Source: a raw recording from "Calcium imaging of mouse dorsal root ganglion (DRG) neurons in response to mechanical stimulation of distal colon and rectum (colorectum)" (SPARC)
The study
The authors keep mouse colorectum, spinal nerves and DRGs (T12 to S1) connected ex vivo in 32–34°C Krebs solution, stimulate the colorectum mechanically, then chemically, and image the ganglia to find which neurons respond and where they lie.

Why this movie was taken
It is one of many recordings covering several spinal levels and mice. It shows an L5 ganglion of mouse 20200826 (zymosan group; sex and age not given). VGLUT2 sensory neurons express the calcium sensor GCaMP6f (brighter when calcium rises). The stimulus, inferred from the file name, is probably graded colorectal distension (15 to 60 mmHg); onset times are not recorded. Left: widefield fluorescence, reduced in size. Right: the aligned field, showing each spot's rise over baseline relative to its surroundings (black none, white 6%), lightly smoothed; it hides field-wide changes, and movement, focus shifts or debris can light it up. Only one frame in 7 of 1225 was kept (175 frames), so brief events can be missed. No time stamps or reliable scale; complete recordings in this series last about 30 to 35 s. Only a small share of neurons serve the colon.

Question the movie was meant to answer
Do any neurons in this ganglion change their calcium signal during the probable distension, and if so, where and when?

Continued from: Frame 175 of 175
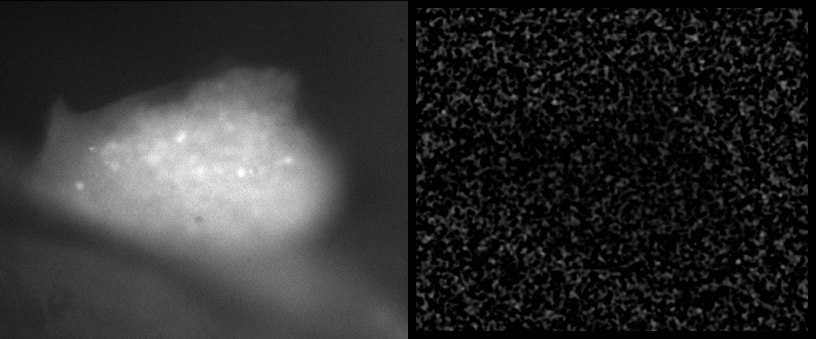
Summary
Sensory neurons in this L5 ganglion send one axon branch to the body and another to the spinal cord. In colonic afferents, wall stretch opens mechanically gated channels. Spikes can then invade the soma, where calcium enters and GCaMP6f brightens. Times below assume the usual 30–35 s recording.

The ganglion was displaced four times, each time further than the last, at about 1.5 s (frames 8–31), 7–8 s (frames 41–64), 13–15 s (frames 74–97) and 18–21 s (frames 106–129). Each hold lasted about 4–5 s, with pauses of about 1.5–2 s. The fourth, close to one cell body's width, also shifted the ganglion relative to the tissue beneath it, and recovery from it was incomplete at the end. This schedule probably marks the 15, 30, 45 and 60 mmHg steps, felt as a pull through the nerve. About a dozen somata glowed throughout, and most shared a weak initial offset that declined slowly. None brightened convincingly with a step.

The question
No neuron showed a convincing calcium rise during any of the four probable pressure steps or their releases. Apart from optical specks, local rises stayed within about 1.5%. In an L6 distension recording of the same dataset, responding somata flashed by about 4–6% at the same frame numbers (8, 40, 73 and 105, and at the release near 131). The ganglion's overall brightness changed by less than 0.2% with each step, so no field-wide rise was hidden. The brightest soma, toward the upper edge, is not a good candidate: its weak rise was present before the first step, was shared with other bright somata and broke up where specks on the optics cross it. One soma near the blunt end stood 1–1.5% above its surroundings during the fourth step (frames 107–129) and did so again in a second recording, but it tracked the movement and had no fast onset. The silence fits earlier work, where only 7 of 791 colorectal afferents found in L5 to S1 lay in L5 (PMC6513768). Weak or brief firing could have been missed, and other focal planes were not seen.

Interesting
1. The ganglion's movement is a clock for the unrecorded stimulus. Its four equal, evenly spaced holds repeat in a second recording of this ganglion, and the L6 neurons fire on the same schedule. I am fairly confident that the steps are pressure, less so that traction through the nerve is the route. Synchronised pressure recording and repeats with the nerve slackened would test it.

2. One blunt-end soma's relative brightness grew with the second to fourth steps. L5's few known colorectal afferents are high-threshold, so a weak response is conceivable, but its surroundings dimmed as the ganglion moved. Confidence in a calcium change is low. Full-rate imaging with a calcium-insensitive red reference would separate these.

3. A few somata stayed much brighter than their neighbours. They may express more indicator, hold higher resting calcium, lie shallower or be unhealthy. I am confident of the difference, not its cause. Focal stacks, a ratiometric or lifetime calcium sensor, viability dye and a final KCl challenge would help, and KCl would also show whether quiet neurons can respond.

